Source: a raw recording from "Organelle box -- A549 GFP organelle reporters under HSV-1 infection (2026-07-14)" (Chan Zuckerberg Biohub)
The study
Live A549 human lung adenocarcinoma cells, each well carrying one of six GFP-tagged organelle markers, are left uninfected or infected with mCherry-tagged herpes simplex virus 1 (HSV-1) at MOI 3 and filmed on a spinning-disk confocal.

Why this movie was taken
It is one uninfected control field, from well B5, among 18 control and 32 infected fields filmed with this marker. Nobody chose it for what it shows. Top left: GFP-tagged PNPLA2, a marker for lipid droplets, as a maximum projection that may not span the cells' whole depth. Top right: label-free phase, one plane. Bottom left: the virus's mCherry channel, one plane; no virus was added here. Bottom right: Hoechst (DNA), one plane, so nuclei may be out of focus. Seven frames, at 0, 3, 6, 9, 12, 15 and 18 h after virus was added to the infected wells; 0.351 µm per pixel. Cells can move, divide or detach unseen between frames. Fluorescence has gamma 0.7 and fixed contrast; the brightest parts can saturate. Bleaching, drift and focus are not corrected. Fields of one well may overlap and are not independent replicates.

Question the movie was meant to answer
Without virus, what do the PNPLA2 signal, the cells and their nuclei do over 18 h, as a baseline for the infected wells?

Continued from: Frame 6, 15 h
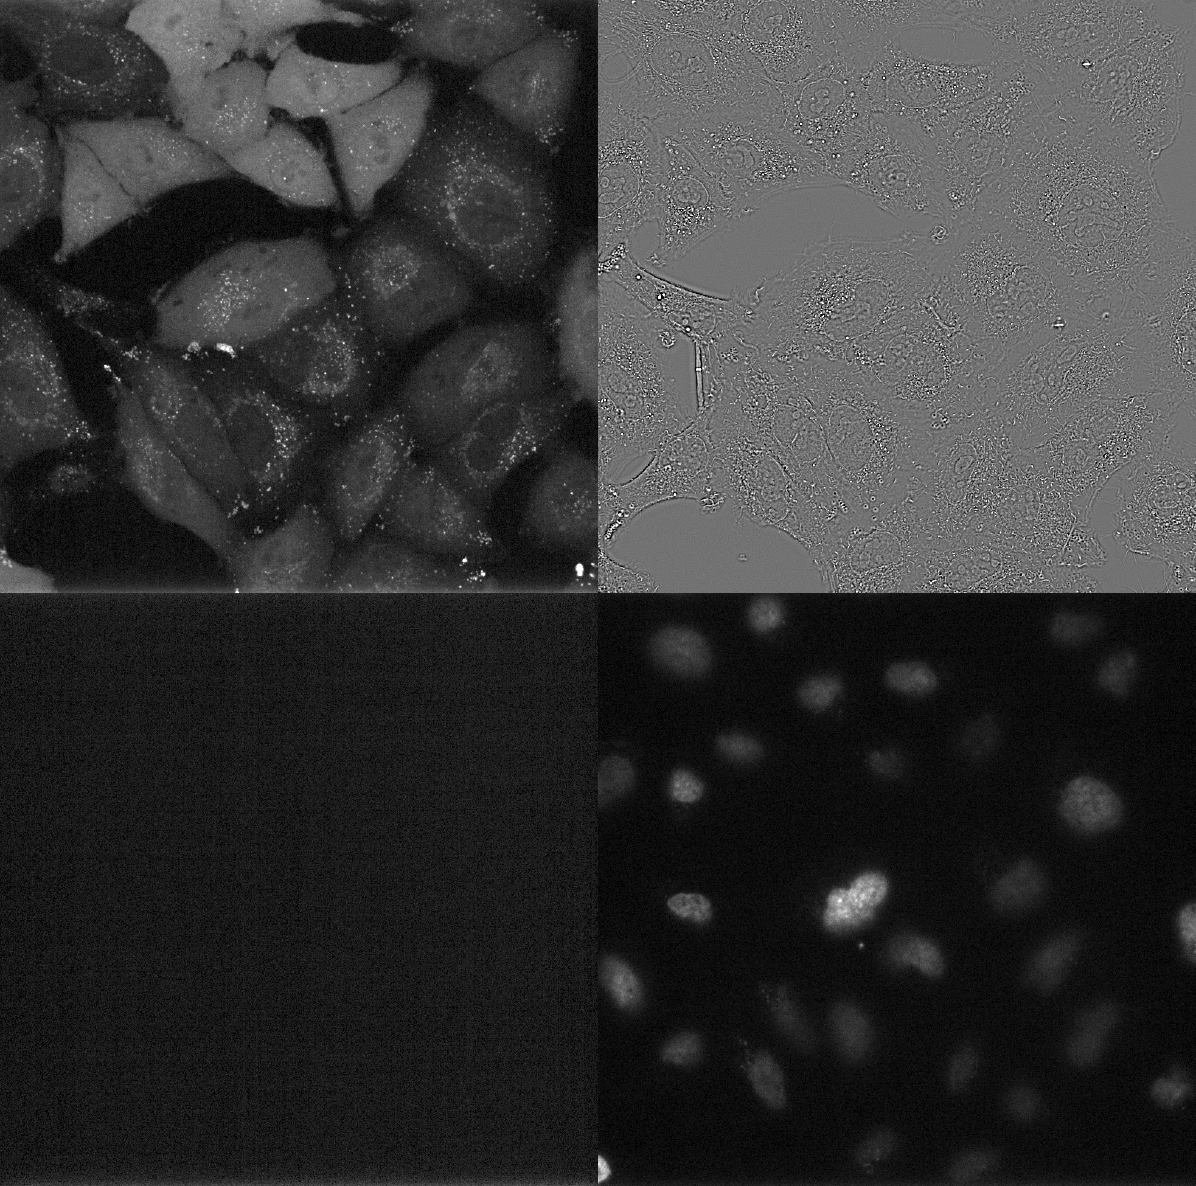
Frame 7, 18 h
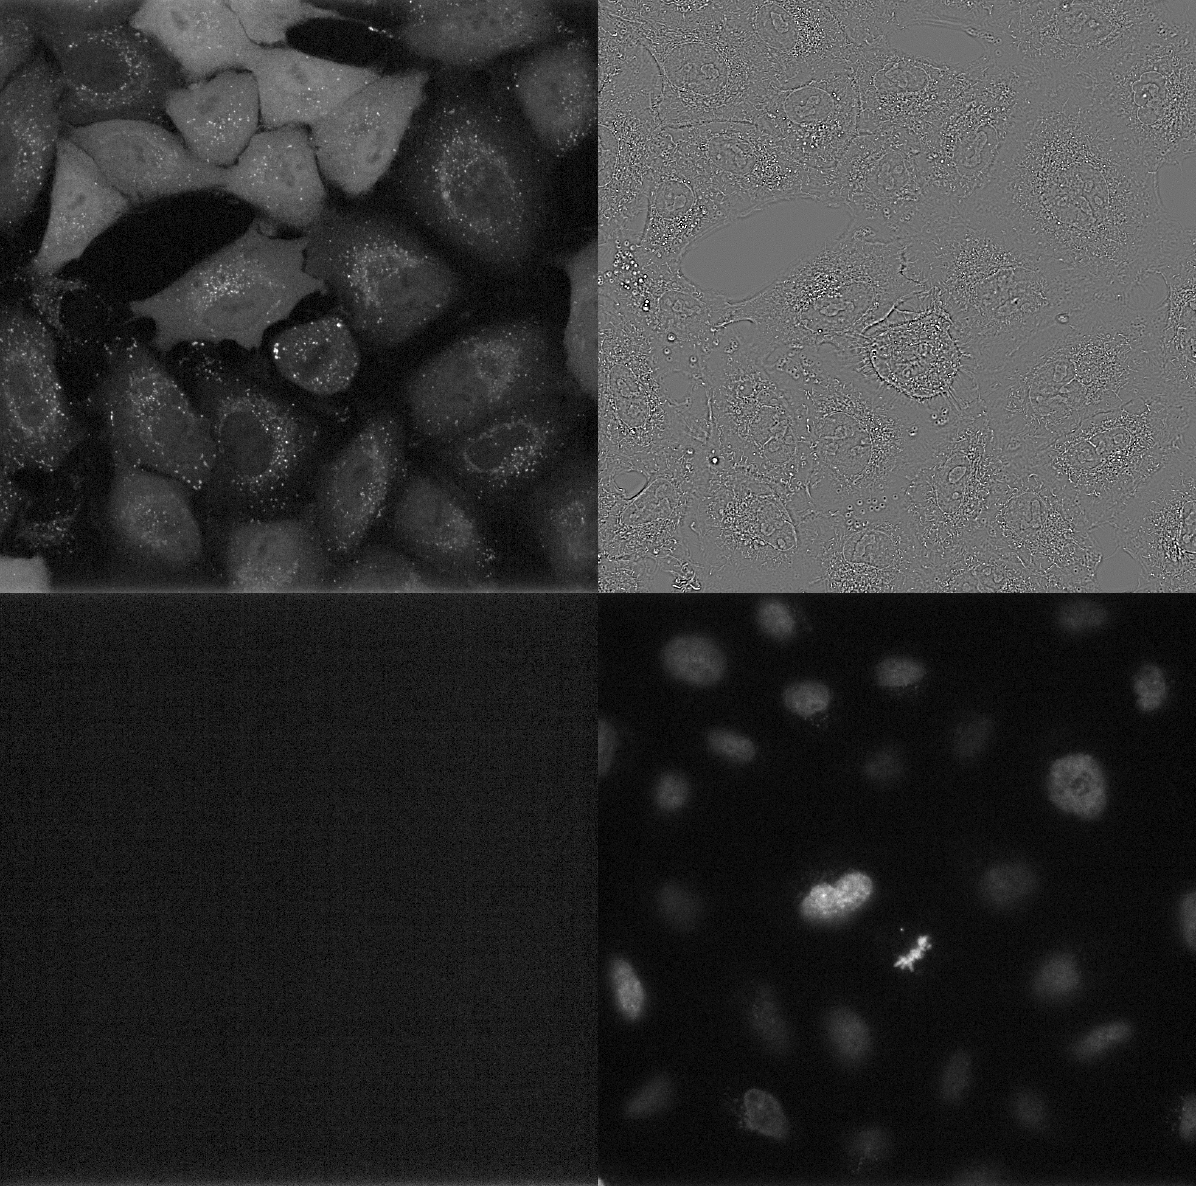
Division continues to the end, and this frame catches one cell at or near metaphase. Beneath the bright cell with the lobed nucleus, a flat cell whose nucleus was still interphase-like at 15 h has rounded up, with its DNA condensed into a ragged plate about 15 µm long and retraction fibres holding it to the substrate. A tiny separate DNA spot nearby need not be an unaligned chromosome, because similar spots have sat in or beside this cell in every earlier frame. Its PNPLA2 puncta are scattered through the cytoplasm with no strong overall bias to the edge, though the brightest lie at the cortex, ready to be shared between daughters.

The thread-like PNPLA2 cell's presumed daughters have spread into the gaps, their nuclei now about 68 µm apart and the strand gone, consistent with abscission. The lobed-nucleus cell remains undivided; its edge is scalloped between anchored points, and the bright clumps there have mostly gone.

Elsewhere, puncta remain perinuclear and change little from 15 h, but the brightest are about half as strong as at 0 h. With mCherry still at background, droplet rearrangement, puncta dimming, rounding and DNA condensation all belong to the uninfected baseline.

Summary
These uninfected A549 cells keep PNPLA2 (ATGL), the lipase that starts triglyceride breakdown, in a diffuse pool and in puncta that are probably lipid droplets. The marker shows where the enzyme is, not lipid content or breakdown rate. From 0 to 6 h the cells mainly migrated and spread, while puncta moved between compact clusters, perinuclear crescents and thin cytoplasm, probably along microtubules. Puncta dimmed most over the first 12 h; some regrouped beside nuclei, but without regaining brightness.

Proliferation then dominated. Chromatin condensed at the nuclear rim in a narrow cell at 6 h, and by 9 h two cells with smooth nuclei had replaced it. Up to eight divisions probably finished between frames by 15 h, judged from new boundaries and paired nuclei. A multi-micronucleated cell also resolved into two one-nucleus neighbours by 12 h, without visible condensation. Two cells were caught in mitosis: one rounded with clumped DNA at 12 h, one at or near metaphase at 18 h. In both, the brightest puncta lay at the edge and fainter ones were spread through the cell. By 18 h cells had filled much of the open space.

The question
The movie answers it partly. Without virus, PNPLA2 puncta persist and rearrange for 18 h, but the brightest fall to about half while the diffuse pool loses about a fifth. Puncta do not blur, so focus is an unlikely main cause; bleaching, lipid use and lipase leaving droplets remain possible. Two other uninfected fields lost about a third or more of puncta brightness, and one infected field dimmed similarly, so dimming alone does not mark HSV-1. Cells migrate, divide and become more crowded, and no clear death was seen. Nuclei can be lobed, rim-condensed (6 h), clumped (12 h) or plate-like (18 h), so these shapes and cell rounding are not specific to HSV-1. mCherry stays at background in all frames. The 0 and 18 h frames show the net change best, and 9 to 15 h the divisions. One field at 3 h intervals cannot give rates or well-to-well variation.

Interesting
1. Lobed nuclei may smooth without mitosis. One two-lobed nucleus in the lower island became a single elongated outline by 18 h in a cell that did not divide, whereas the notched nucleus near the upper right divided and one daughter still looks notched. The narrow cells' daughters look smooth, but out of focus. Rotation in a single plane could mislead, and release from squeezing could explain real smoothing. Confidence is low; track lamin-labelled cells every 5 min in 3D.

2. The PNPLA2 pattern seems to pass to daughters. Bright cells gave bright daughters, and both presumed daughters of the thread-like cell kept sparse signal and almost no diffuse pool. Stable expression differences are likely, and the threads might be mitochondria, ER or autofluorescence. Confidence is moderate; sort clones, co-stain organelles and droplets, and image untagged cells.

3. Small Hoechst-positive dots lie beside several nuclei in every frame, and a few larger ones stay in or near one cell from 0 h to its metaphase at 18 h. They could be micronuclei, mitochondrial DNA, trapped dye or mycoplasma, which would alter the baseline. The dots are clear but their identity is not; test with mycoplasma PCR, anti-DNA and mitochondrial staining, and unstained controls.

